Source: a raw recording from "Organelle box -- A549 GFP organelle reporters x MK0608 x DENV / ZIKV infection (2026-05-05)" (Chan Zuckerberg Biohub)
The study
Live A549 human lung adenocarcinoma cells carry one GFP organelle marker and one mCherry virus reporter. They are left uninfected or infected with dengue or Zika virus, with MK-0608, an inhibitor of viral genome replication, or its solvent DMSO.

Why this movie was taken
It is one of many fields filmed to compare organelles and reporter across conditions; nobody chose it for what it shows. This field, from well E4, has Zika virus and DMSO. Sister movies show the same well, uninfected DMSO (E2) and uninfected MK-0608 (E3). Top left: GFP-SEC61B (endoplasmic reticulum), a maximum projection that may not span the cells' whole depth. Top right: label-free phase, one plane. Bottom left: mCherry pAL17, a Zika translocation sensor; from general knowledge, such sensors are anchored in the endoplasmic reticulum and move into the nucleus once cut by the viral protease. Bottom right: merge, GFP green, mCherry magenta. Four frames, at 0, 6, 12 and 18 h after the first; filming began a few hours after virus was added, dose not given. Cells can move, divide or detach unseen between frames. 0.353 µm per pixel; gamma 0.7, fixed contrast, brightest parts can saturate; no bleaching, drift or focus correction.

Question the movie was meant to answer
Do the distribution of the endoplasmic reticulum marker, the location of the sensor and the look of the cells change over 18 h in the Zika-infected well, and if so, when and in which cells?

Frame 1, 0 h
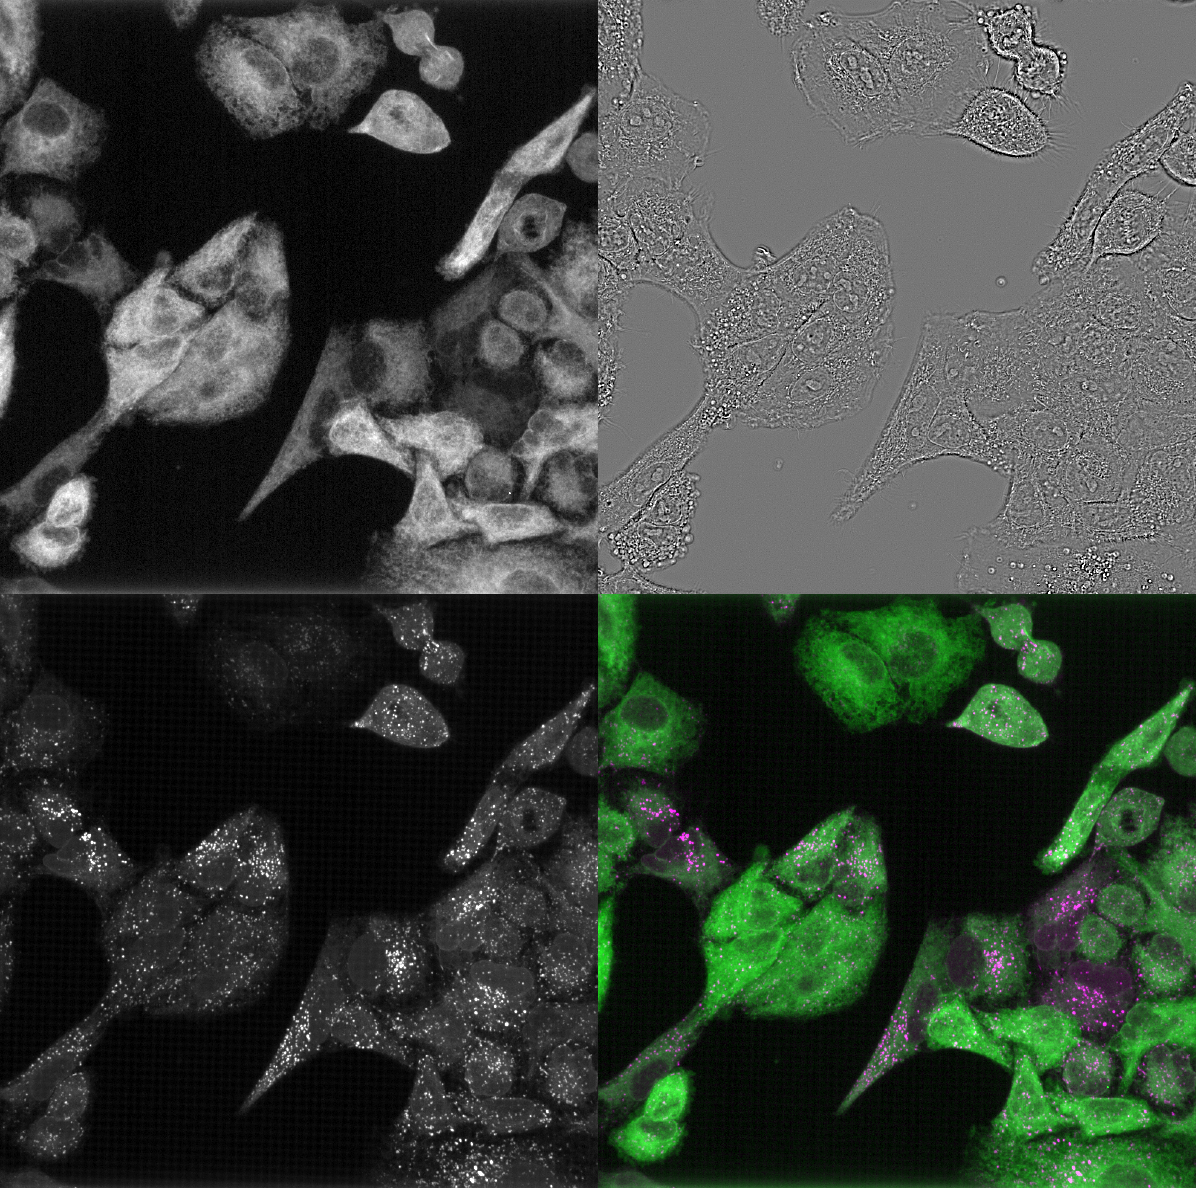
These A549 lung epithelial cells carry two reporters. SEC61B, part of the translocon that threads new proteins into the endoplasmic reticulum, marks the membrane that Zika is known to remodel into replication compartments. The pAL17 sensor is thought to be tethered to that membrane until the viral NS2B-NS3 protease cuts it, freeing mCherry to enter the nucleus. With only DMSO present, genome replication is unhindered, so the test is whether and in which cells the reticulum reorganises and mCherry relocates.

At this early point the cells look largely healthy. Spread cells form islands, and their reticulum fills the cytoplasm as a fine mesh around dark nuclei, without one dominant juxtanuclear mass. SEC61B level varies widely between neighbours, probably from uneven expression. The population is still cycling: a rounded cell at the right edge excludes SEC61B from a central zone, as in mitosis, and two rounded cells joined by a narrow neck are probably finishing division.

The sensor appears mostly as cytoplasmic puncta, perhaps aggregates or lysosomal mCherry, over a faint diffuse pool. A few SEC61B-poor cells show dim nuclear mCherry, which could be baseline leakage or slight early cleavage. No nucleus is strongly filled, so extensive protease activity is not evident yet.

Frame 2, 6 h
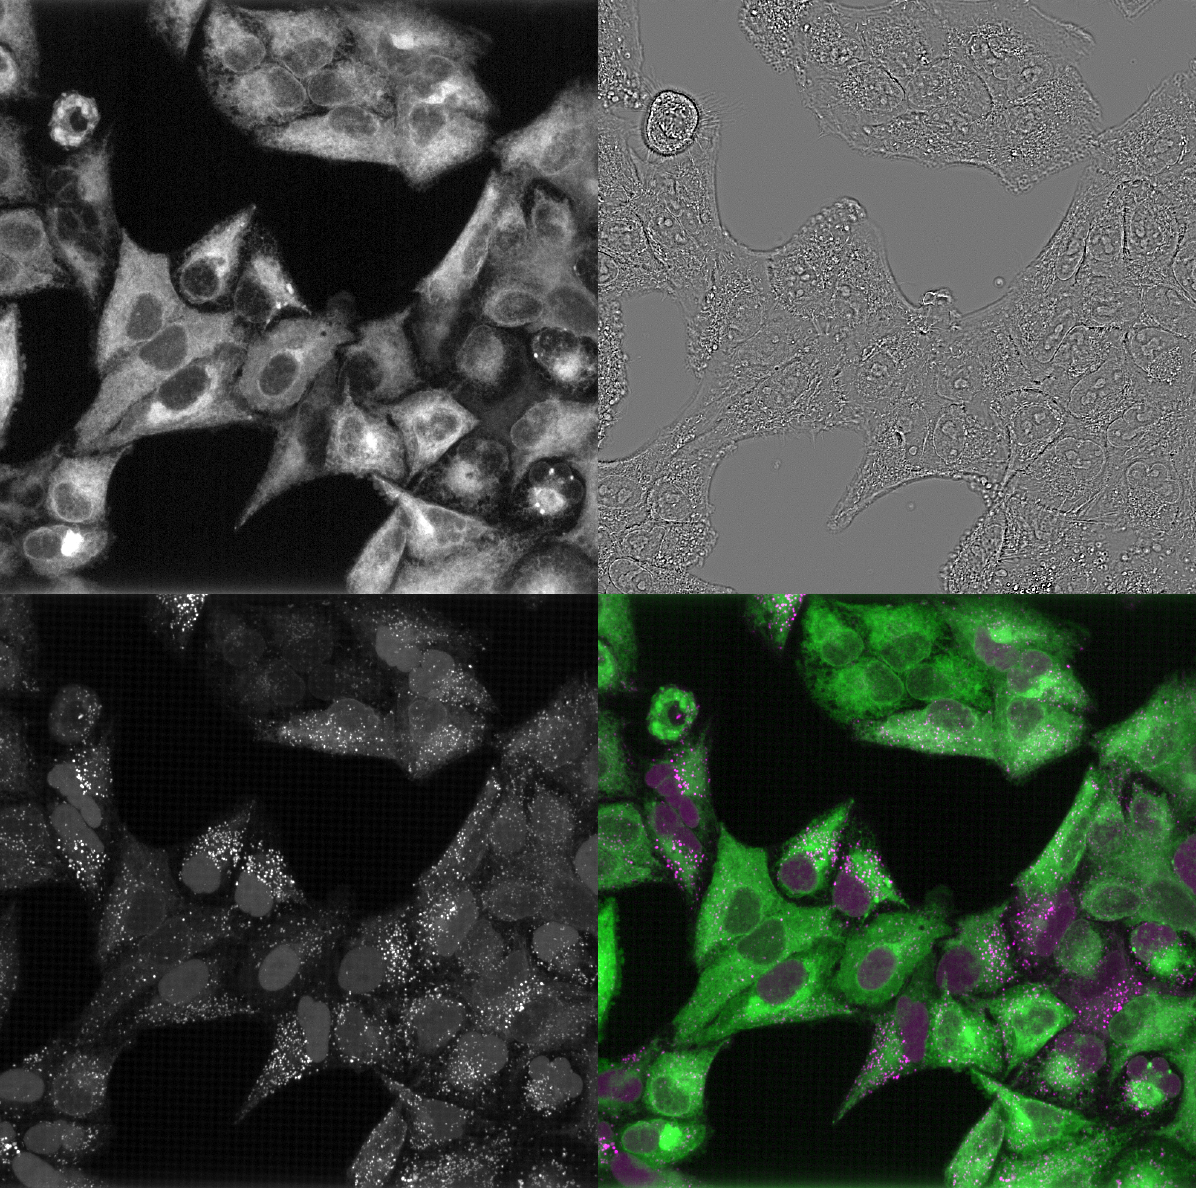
Zika protein production has probably become substantial in many cells: mCherry now fills their nuclei, as expected if NS2B-NS3, translated from viral RNA, is cutting the sensor from the reticulum. The cytoplasmic puncta persist, so they probably represent a separate pool that cannot enter the nucleus.

The reticulum is reorganising in a subset of cells. SEC61B gathers into a bright mass beside the nucleus: one near the lower right sits against a lobed, mCherry-filled nucleus, and the brightest, at lower left, also lies beside a clearly filled one. In other Zika infections, such perinuclear clusters contain viral replication proteins (PMC10754076), but SEC61B alone cannot identify them here. Order varies between cells. Some filled nuclei lie in an almost even mesh, so cleavage can become detectable first; yet two cells at the edge of the lower-right island have gathered SEC61B while nuclear mCherry only matches their cytoplasm. Weak sensor expression could hide cleavage in those.

Infection looks uneven: several neighbours in the central and upper islands keep an even reticulum and dim nuclei. Most cells remain spread, and the islands have joined, so widespread death is not evident. One rounded cell at upper left could be mitotic or dying.

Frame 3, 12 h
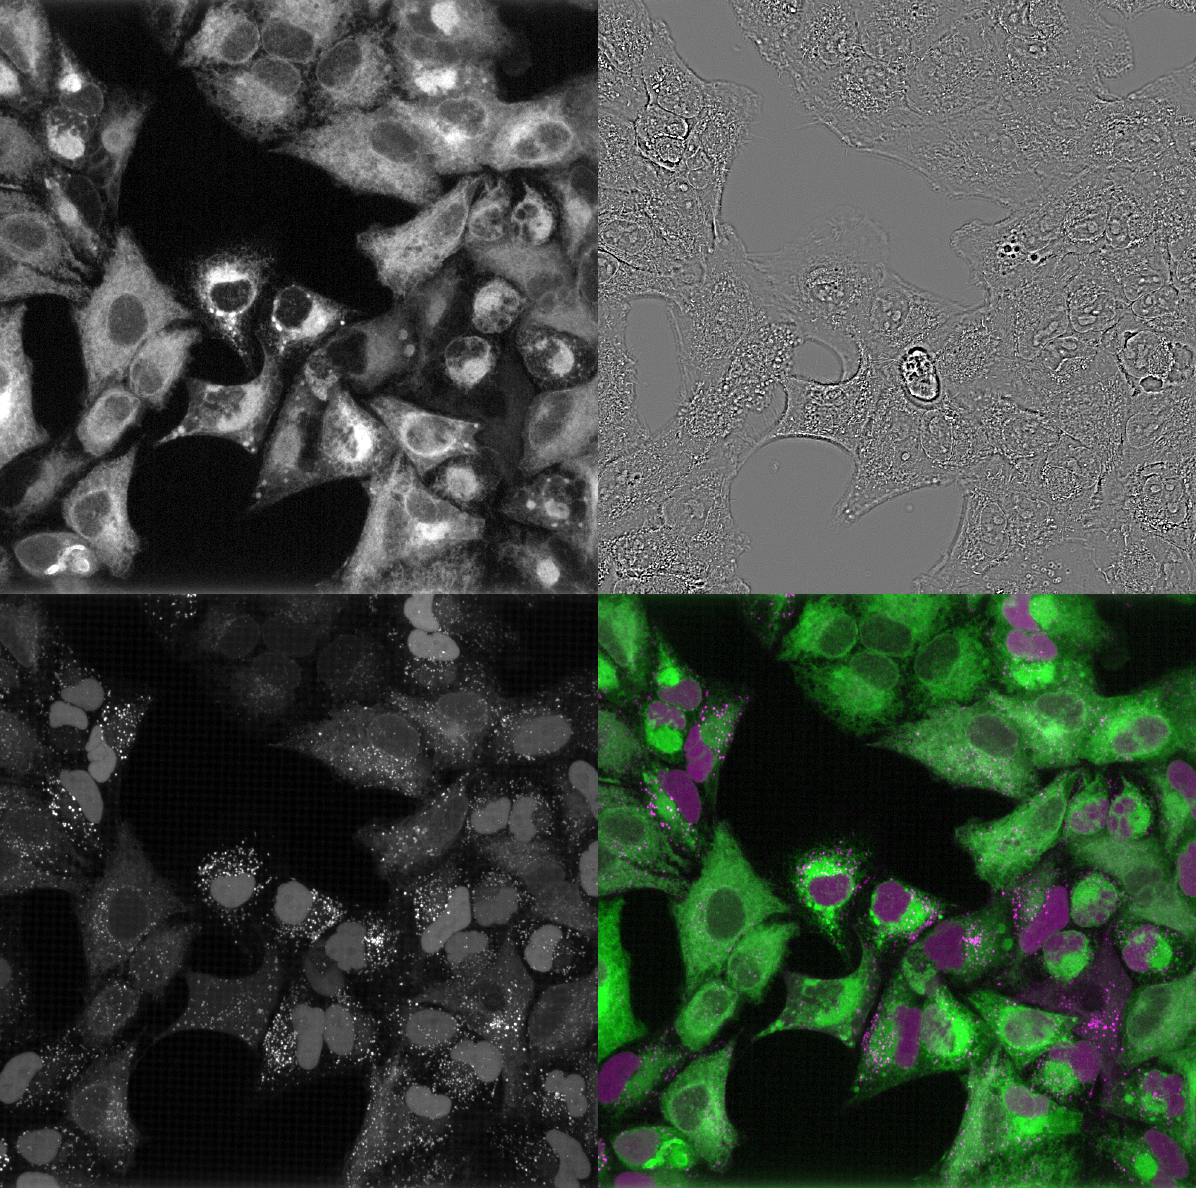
Infection has probably advanced in a growing fraction of cells: more nuclei hold mCherry, and several already positive have brightened, as continued protease cutting would produce. The gain is not universal. Two filled nuclei of the central island have no clear filled counterpart now; one may belong to the small rounded cell in the centre, whose crumpled SEC61B and diffuse mCherry suggest dying.

Reticulum remodelling is catching up. Two neighbours bordering the central gap, mCherry-positive at 6 h with only moderate gathering, have drawn SEC61B tightly around their nuclei while nuclear mCherry rose about 1.5-fold. In phase a thin lamella still spreads beside one, so its reticulum contracts without the whole cell rounding. The reverse order also appears: in the upper right, a dense SEC61B mass lies beside a nucleus whose mCherry is still low. At lower left, the solid mass of 6 h is replaced by curved bands and hollow rings, perhaps membrane whorls or vacuoles. Elsewhere compact masses press into kidney-shaped or lobed nuclei, probably including growing replication membranes.

Near the rounded upper-left cell's former place, two adjacent cells now have filled nuclei and separate SEC61B masses; division would explain this, though tracking is uncertain. Clear spaces open beside one positive cell near the right edge. The upper island and left-central cells keep an even mesh and dim nuclei.

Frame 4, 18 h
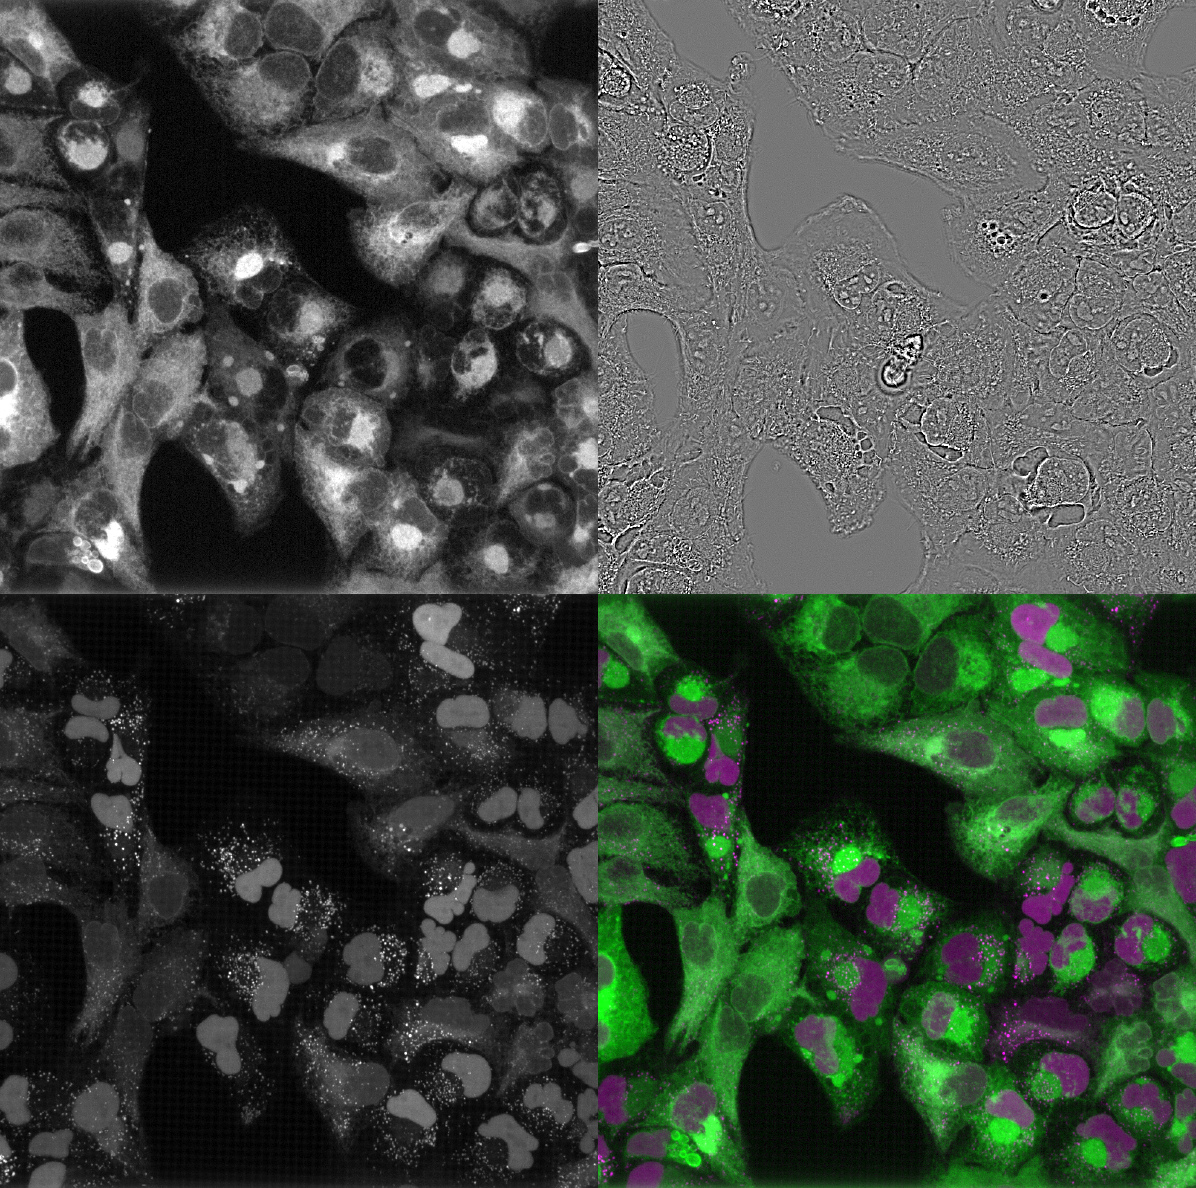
Infected cells now seem to be consolidating their reorganised reticulum. In many mCherry-positive cells, especially toward the lower right, SEC61B is concentrated in a compact, often rounded mass beside an indented or lobed nucleus, with sparse mesh outside. Other Zika-infected cells develop a similar single compartment, rich in viral RNA, beside a bean-shaped nucleus (PMC8699624), though SEC61B cannot separate it from stressed or overloaded reticulum.

The two cells bordering the gap show that a tight collar need not be an end state: their mesh has spread outward again, by several micrometres in the better-exposed one, leaving a dense mass beside each newly lobed nucleus.

Cleavage has also caught up in later cells. In the upper right, the nucleus that was dim beside a dense mass at 12 h is probably the one now strongly filled, its mCherry more than doubled, so there remodelling was visible first. Overall, positive nuclei brighten more than they multiply. The upper island and left-central cells largely keep dim nuclei and an even mesh.

The rounded central cell is now a small, beaded remnant, confirming death rather than division. Most positive cells remain attached, but smooth clear spaces now border several of them and two neighbours in the upper right have rounded. The spaces could be vacuoles or gaps between cells.

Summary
Zika translates and replicates its genome on the endoplasmic reticulum, where NS2B-NS3 protease should cut pAL17 and release mCherry into the nucleus. At 0 h, most A549 cells kept SEC61B in an even mesh; mCherry was mainly punctate, with at most dim nuclear signal. By 6 h, mCherry had filled many nuclei, including some in cells with an even mesh, while other cells had begun gathering SEC61B beside the nucleus. By 12 h, more nuclei were positive and brighter, and dense reticulum pressed into many of them. Two cells bordering the central gap drew SEC61B into tight perinuclear collars. By 18 h, these two had spread their mesh again but kept dense masses, and compact masses beside lobed nuclei were common in positive cells. These are probably replication-associated membranes, though SEC61B cannot identify them. The upper island and left-central cells stayed mostly dim. One rounded cell became a remnant, but most positive cells remained attached.

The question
Yes, all three change. Sensor relocation is clearest: evident by 6 h and brighter at 12 and 18 h, opposite to bleaching. Nucleus-sized regions of strong mCherry number about 0, 1, 12 and 23 at the four times. Another field of this well gives about 1, 3, 11 and 19, whereas two uninfected DMSO fields and one uninfected MK-0608 field never exceed two. SEC61B gathers in some cells at 6 h and forms compact masses mainly in positive cells by 18 h; in the uninfected fields the mesh becomes more even instead. Those fields do contain dim nuclear mCherry, puncta, mitoses and occasional multilobed or multiple nuclei, so none of these alone marks infection. The contrast supports attributing filled nuclei and compact masses to Zika, although one infected well is not replication and no infected well with MK-0608 was available.

Order is mixed. Some positive cells at 6 h lack masses, yet an upper-right cell has a dense mass at 12 h and a filled nucleus only at 18 h, if it is the same cell. Two filled central nuclei at 6 h could not be followed. Nuclear deformation is clearest at 12 and 18 h; clear spaces appear beside one positive cell at 12 h and several at 18 h; death is limited.

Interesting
1. Compact SEC61B masses lie in the hollows of kidney-shaped or lobed nuclei at 12 and 18 h. A Zika compartment rich in double-stranded RNA beside a bean-shaped nucleus is known from other cells (PMC8699624). Growing membranes, or cytoskeleton rearranged around them, may deform the nucleus. The association is clear, the cause uncertain. Staining for double-stranded RNA, NS3, lamin and microtubules, plus electron microscopy and MK-0608 added after infection, would test it.

2. The two gap-bordering cells collapse their reticulum at 12 h and re-extend it by 18 h. This could be a passing stage of remodelling, or merely reflect migration or a stress response. I am fairly confident of the change, not its meaning. Imaging every few minutes with labelled microtubules and a calcium or stress reporter, in infected and uninfected cells, would separate these.

3. Smooth clear spaces border some positive cells in phase from 12 h, and more at 18 h; none were evident in the three uninfected fields. They could be vacuoles, as in the vacuolating, paraptosis-like death reviewed for Zika (PMC6971992), or gaps left by retracting neighbours. Confidence in their nature is low. A plasma-membrane dye, an extracellular fluid tracer and longer imaging with a death dye would decide.

4. At lower left, a solid SEC61B mass at 6 h gives way to bands and hollow rings at 12 and 18 h beside an mCherry-filled nucleus. Membrane whorls, swollen reticulum or reticulum being digested are all possible. Electron microscopy with a lysosome marker would distinguish them.

